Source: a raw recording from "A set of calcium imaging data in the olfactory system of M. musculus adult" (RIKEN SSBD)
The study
In vivo two-photon GCaMP imaging of sensory neurons, their axon terminals in the olfactory bulb, and mitral/tufted cells, comparing activity during nasal airflow and during odors. This is one trial of a series on mechanosensory (airflow) responses; nobody chose it for what it shows, so it may be uneventful.

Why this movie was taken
To record olfactory sensory neuron cell bodies in the olfactory epithelium of a living mouse during artificial sniffing (one cycle per 0.6 s, inferred), then probably an unnamed odor. Site and odor are inferred from a folder name. Stimulus times were not recorded; odor onset at about 49 s is inferred from sampled trials of the series. GCaMP (variant not recorded) brightens when calcium rises. Both panels show the same 509 x 24 µm strip, 0.66 µm per pixel, enlarged 3x. Top: lightly smoothed fluorescence, fixed contrast. Bottom: dF/F against the 42-47 s mean, 3 µm blur: black no change, red to yellow to white increase (white +90% or more), blue to cyan decrease. 282 frames, 0.106 s apart, each the mean of 3 scans, cover 30.0-59.8 s of a 60 s recording. No motion or bleaching correction; airflow may move the tissue. Detector offset is not subtracted.

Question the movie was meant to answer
Does fluorescence in these cell bodies change during artificial sniffing or around the probable odor, and if so where, when and in which direction?

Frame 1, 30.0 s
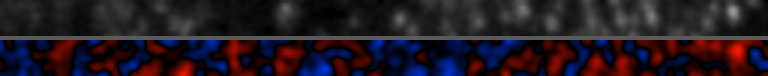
The cells here are olfactory sensory neurons in the nasal epithelium of a living mouse, and each packet of artificial airflow should reach their cilia about every 0.6 s. In these neurons an odorant receptor normally raises cAMP through Golf and adenylyl cyclase III. CNG channels then open, and calcium enters and recruits a chloride current that depolarises the cell. Spikes and voltage-gated channels carry the calcium rise into the soma, where GCaMP reports it. Other work indicates that some of these neurons also respond to airflow pressure through the same cAMP cascade, so the trial asks whether airflow alone, and later a probable odor, moves somatic calcium.

At present the epithelium shows no coordinated response. Small rounded profiles, probably somata, rest at different brightness, which may reflect resting calcium, GCaMP level or depth in the focal plane. Their dF/F is a fine patchwork of small rises and falls, as expected from photon noise in dim cells. The strongest rise lies at one of the brightest somata, slightly off its centre. That neuron may hold more calcium now than during the 42-47 s reference, but a tissue shift of a few micrometres could look the same, and one frame cannot show whether it follows the airflow.

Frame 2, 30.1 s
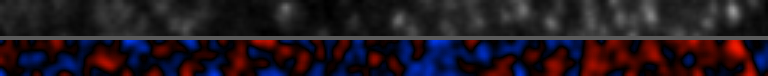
The olfactory sensory neurons show no clear calcium response over this tenth of a second, about one sixth of an inferred sniff cycle. The same somata keep nearly the same brightness, while most of the small dF/F rises and falls rearrange between frames. That favours photon noise over calcium in individual cells, because a somatic GCaMP signal usually takes several tenths of a second or more to decay.

Two features are less random. The rise beside the brightest soma persists, so noise alone is now a weaker explanation for it. Weak increases also join up across the neighbouring cluster of bright somata, while the dimmer tissue near mid-strip reads mostly below reference. Those neurons may share slightly higher calcium, but a small shift in focus, or slow drift or bleaching before the 42-47 s reference, could produce the same regional offset. Only a repeat every 0.6 s would tie it to airflow.

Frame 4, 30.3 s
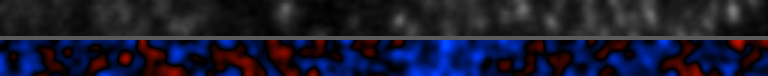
The olfactory sensory neurons still show no cell-by-cell calcium response, but the weak regional rise seen earlier has gone. The cluster of bright somata that read above reference at 30.1 s breaks up by 30.2 s and is mostly at or below it by 30.3 s. The rise at the brightest soma also shrinks to a remnant at its edge. Meanwhile the dim tissue near mid-strip, already below reference, reads lower and over a wider area.

Losing the rise across many cells within 0.2 s is faster than GCaMP usually clears from a soma. Because bright cells and dim tissue fall together, a small tissue or focus shift, probably from airflow or breathing, fits better than many neurons lowering calcium at once. A whole-field brightness fluctuation is also possible.

Neither bleaching nor slow drift can explain so quick a reversal in the cluster. The lasting mid-strip deficit is different: bleaching before the later reference would make this tissue read high, not low, so a slow focus drift or a later rise in resting signal there fits better. Less than one inferred sniff cycle has passed, so rhythm remains untested.

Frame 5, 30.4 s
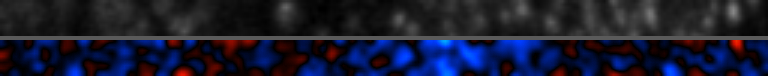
The olfactory sensory neurons still show no clear calcium response, and the epithelium as a whole sits at its lowest so far, about 3% below reference on average. In the cluster of bright somata, weak rises and falls change places without following cell outlines, while the somata themselves look almost the same. That is flicker of the size seen between earlier frames.

Two local differences persist. The dim tissue near mid-strip stays below reference, now by about 10%, and is lowest near one edge of the strip. Part of that deepening is the drop shared by the whole epithelium. The rest could be a slow tissue or focus shift, or a later rise in resting calcium there. Because this tissue is dim, a small absolute change also gives a large dF/F.

The brightest neuron again reads high mainly at one edge, slightly more than at 30.3 s. An edge-only rise suggests displacement more than calcium filling its soma. Less than one inferred sniff cycle has elapsed.

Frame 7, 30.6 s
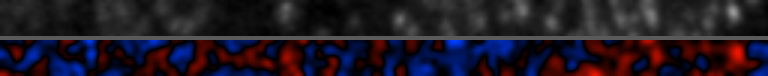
The olfactory sensory neurons now show a weak regional rise rather than clear responses in single cells. Between 30.5 and 30.6 s, patches above reference join across the cluster of bright somata, and the deficit in the dim mid-strip tissue becomes shallower and more broken. The cluster was last raised at about 30.1 s, so it has fallen and recovered in roughly 0.5 s, close to the inferred 0.6 s sniff cycle. That is the first hint of an airflow rhythm, but one return does not establish it.

If calcium were responsible, receptor-driven entry would have to rise weakly in many neurons together. Bright and dim tissue recover together, as they fell together, so airflow or breathing moving the epithelium through focus still fits better.

In the brightest neuron the rise now covers more of the soma, though still off-centre. This weakens my edge-only argument for displacement without excluding it.

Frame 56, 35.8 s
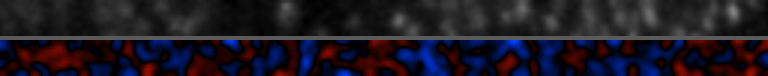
The olfactory sensory neurons now share a brightness rhythm at the inferred sniff rate. The whole strip brightens once in every cycle between 30.6 and 35.8 s, about 0.6 s apart, by roughly 3-8% from trough to crest. Bright somata and dim tissue rise together each time, so a rhythm is established even though its cause is not.

No soma becomes newly active, and the same somata hold nearly the same brightness. The brightest neuron reads near reference at 35.8 s because this moment is low in the cycle. Averaged over cycles it still sits about 4% above reference, so either slightly higher resting calcium or a slow shift in focus remains possible there.

In the last cycle most of the strip is at or below reference at 35.2-35.3 s, rises abruptly at 35.4 s and is mostly back by 35.7 s. Airflow-gated cAMP signalling could excite many neurons together, but a rise shared with dim tissue and lost within 0.3 s fits poorly with somatic GCaMP. Tissue movement or a change in collected light is likelier, and sideways movement is far too small to produce it.

The mid-strip deficit has shrunk from about 6% to 1-2% and reverses briefly at 35.4 s, so it reflects a slow drift with the shared rhythm on top.

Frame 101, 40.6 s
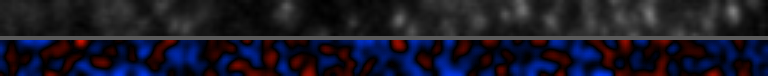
The olfactory sensory neurons continue the same rhythm without building up calcium from cycle to cycle. The epithelium brightens in each successive 0.6 s cycle to 40.6 s, with no soma newly active. The mid-strip deficit no longer stands out from its surroundings, so it was not a lasting local calcium state. The brightest neuron is drifting slowly down, from about 4% to 2% above reference averaged over cycles.

In the last cycle most of the strip is below reference at 40.0-40.1 s, jumps at 40.2 s, stays raised at 40.3 s and is largely back by 40.4 s. The unbroken series makes artificial airflow the probable driver, since spontaneous breathing would be unlikely to hold so exact a period.

The rise is strongest in the bright somata, as receptor-driven calcium could produce. However, unsubtracted offset would dilute dF/F in dim tissue too, and loss within about 0.2 s remains quick for somatic GCaMP. The somata keep their positions, so airflow moving the epithelium relative to the focal plane still fits better than a sideways shift. A simple focus shift should also darken some cells, though, and practically all the tissue brightens in phase.

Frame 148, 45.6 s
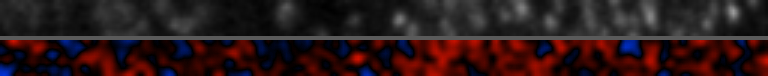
The olfactory sensory neurons remain in the same overall state before the probable odor, with no soma newly active and the shared rhythm still present in every cycle. This moment lies inside the 42-47 s reference, so a zero average here says nothing about a slow calcium change.

The epithelium is raised from 45.0 to 45.2 s, most strongly in the cluster of bright somata at 45.1 s, then sinks to its lowest at 45.5 s and rebounds within one frame at 45.6 s. This shape, a rise within about 0.1-0.2 s and a decline over about 0.4 s, is also the average shape of the earlier cycles.

A steep rise with a slower fall resembles a GCaMP transient, so weak airflow-driven calcium entry in many neurons is plausible. It would have to clear almost completely every 0.6 s, which is fast for a soma. The size of the swing also differs among somata, from a few per cent to about 10%, while its timing hardly differs. Unequal swings argue against a simple whole-field brightness change, but either cell-specific calcium or unequal movement through the focal plane could produce them.

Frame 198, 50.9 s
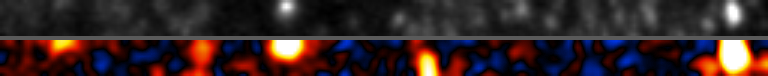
A sparse subset of olfactory sensory neurons has raised its calcium strongly, the first clear cell-specific response of the trial. The rise begins at 48.4-48.6 s in nearly all responders within about one or two frames. Two somata, both already visible at rest, climb fastest and pass +90% by 49.2 and about 49.8 s. An elongated profile near mid-strip reaches about +70%, and about five others rise more weakly, while most of the bright cluster stays near reference. The cells brighten in place beside unchanged neighbours, so a focus or sideways shift fits poorly.

The timing suits the probable odor at about 49 s, slightly ahead of that estimate. Each mature neuron generally expresses one receptor type, so an odorant should recruit only matching cells, probably through cAMP-gated entry followed by spiking.

The two strong somata are still brightening at 50.9 s, more than three sniff cycles after onset, as expected if calcium or GCaMP decays too slowly to clear between sniffs. Their climb looks stepped, with jumps near 48.6, 49.2, 49.8 and 50.4 s, but the unresponsive cluster brightens at the same moments, so the shared rhythm accounts for much of the stepping.

The responders already differ in time course. A weak cell beside the strongest soma is highest at 49.2-49.8 s and has fallen by about a third by 50.9 s while the others hold or climb.

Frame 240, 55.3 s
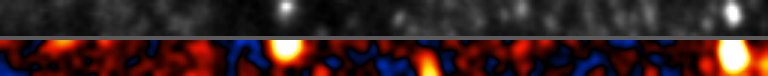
The same sparse set of olfactory sensory neurons holds raised calcium at 55.3 s, nearly seven seconds after the response began, but it has passed its peak. The two strongest somata go on brightening until about 51.6 s and then decline slowly. They stay above +90% in dF/F, yet their dimmer margins in the fluorescence image have lost about 10% of the peak rise. No new strong responder has joined.

The weaker responders have relaxed further. The elongated mid-strip profile has fallen to about half its 50.9 s rise, and the two weaker cells toward the far end of the strip are also clearly lower, though the weakest flickers back up at 54.8 and 55.2 s. Calcium-dependent adaptation probably contributes: in other work, calcium-calmodulin activates PDE1C, which breaks down cAMP, and may lower the CNG channels' affinity for it [PMC8046925]. Falling odor concentration, or slow clearance after odor offset, would look similar because the stimulus times are unknown. Different rates in neighbouring cells are not unusual: olfactory neuron somata elsewhere show diverse time courses [PMC7335155].

The bright cluster still dips at 54.9-55.0 s and recovers by 55.2 s without a lasting rise. The weak responders dip partly with it, so their small modulation cannot be assigned to sniff-locked odor delivery rather than the shared rhythm.

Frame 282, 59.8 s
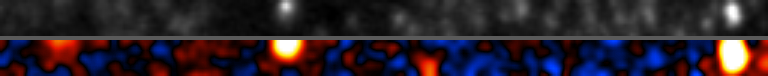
The same sparse neurons still hold raised calcium at 59.8 s, about 11 s after the response began, and no new sustained responder has joined. The two strongest somata remain above +90% in dF/F, but the fluorescence at their margins shows a continuing slow decline, to roughly three quarters of the peak rise. The elongated mid-strip profile has fallen to about half its 55.3 s level, and the weaker cell near the strip's edge beside the strongest soma is also lower. Adaptation or falling odor could explain both. The strong cells may outlast them through better-matched receptors, continued odor or indicator saturation.

The bright cluster's apparent loss since 55.3 s is mainly cycle phase: it is low at 59.2-59.3 s, jumps at 59.4 s, partly holds to 59.6 s and sinks again by 59.7 s. One soma in the cluster rises more than its neighbours before fading, as it has in most earlier cycles, so this is a standing difference between cells and not a new response. Weak airflow-driven calcium there remains possible, but a cell lying where movement changes its brightness most would behave the same way. The sparse sustained rises remain the convincing calcium response.

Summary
Olfactory sensory neurons turn odorant binding into cAMP. CNG channels then open, and spiking carries a calcium rise into the soma. In other work about half of the neurons in the main epithelium also respond to mechanical stimulation, and mechanosensitivity is lost without the CNGA2 channel [PMC4179545]. From 30.0 to about 48.4 s no soma became persistently active. Instead the whole epithelium brightened and dimmed in every cycle, with a period of 0.60 s and a swing of about 3-8% of the strip mean. Each cycle rose within 0.1-0.2 s and declined over about 0.4 s.

At 48.4-48.6 s, slightly before the inferred odor onset, a sparse set of neurons raised calcium almost together: two strong somata, an elongated mid-strip profile and about five weaker cells, beside unchanged neighbours. The strong somata passed +90% by 49.2 and 49.8 s, peaked near 51.6 s and had lost about a quarter of that rise by 59.8 s. The mid-strip profile lost about three quarters, and the weaker cells also declined at differing rates. That selectivity fits odorant receptors matching in only some neurons. Adaptation or falling odor could explain the decline, and the unmarked stimulus cannot separate them.

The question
The movie answers partly. Around the probable odor the answer is clear: fluorescence increases in a sparse set of cells, starting at about 48.5 s and lasting to the end. No cell shows a convincing sustained decrease; the largest late dips are about 5%. A second trial of the same field (47) repeats the same cells, onset and order of strength, so the response is locked to the trial and not spontaneous. That the stimulus was odor remains an inference from timing and selectivity.

For airflow alone, fluorescence does change, in every 0.6 s cycle and over nearly the whole strip in phase, but whether this is calcium is unresolved. The rhythm has the same timing in the second trial, so it follows the artificial sniff and not free breathing. Sideways movement is about 0.05 µm and cannot explain it. The rapid return within each cycle and the shared phase in bright and dim tissue favour movement or altered light collection. A simple focus shift, however, should darken some cells, so weak calcium entry in many neurons is not excluded.

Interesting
1. The strong somata appear to climb in steps at about 48.6, 49.2, 49.8 and 50.4 s, one per sniff, in both trials. Each sniff could deliver a pulse of odor whose calcium adds to the last. Confidence is low, because unresponsive cells brighten at the same moments and dividing by their rhythm removes most of the stepping. Recording odor arrival and a calcium-insensitive dye would test it.

2. The responders have different time courses. A weak cell beside the strongest soma is highest by 49.2-49.8 s and then falls, the mid-strip profile peaks near 51 s and fades, and the strong somata decline slowly. The second trial repeats these differences, as reported for olfactory neuron somata elsewhere [PMC7335155]. I am confident of the difference, not its cause: receptor affinity, adaptation or indicator saturation could differ. A concentration series with unsaturated traces would test it.

3. The airflow rhythm differs in size between somata, mostly from about 3 to 11%, and the pattern repeats closely in the second trial. It could mark airflow-sensitive neurons or simply each cell's depth relative to the focal plane. In the second strong soma the swing stays near 5% after the cell brightens, as expected if movement scales all its light. Confidence that it is calcium is low. Imaging at several depths with a calcium-insensitive reference dye would separate the two, and blocking adenylyl cyclase III would test the cAMP route.

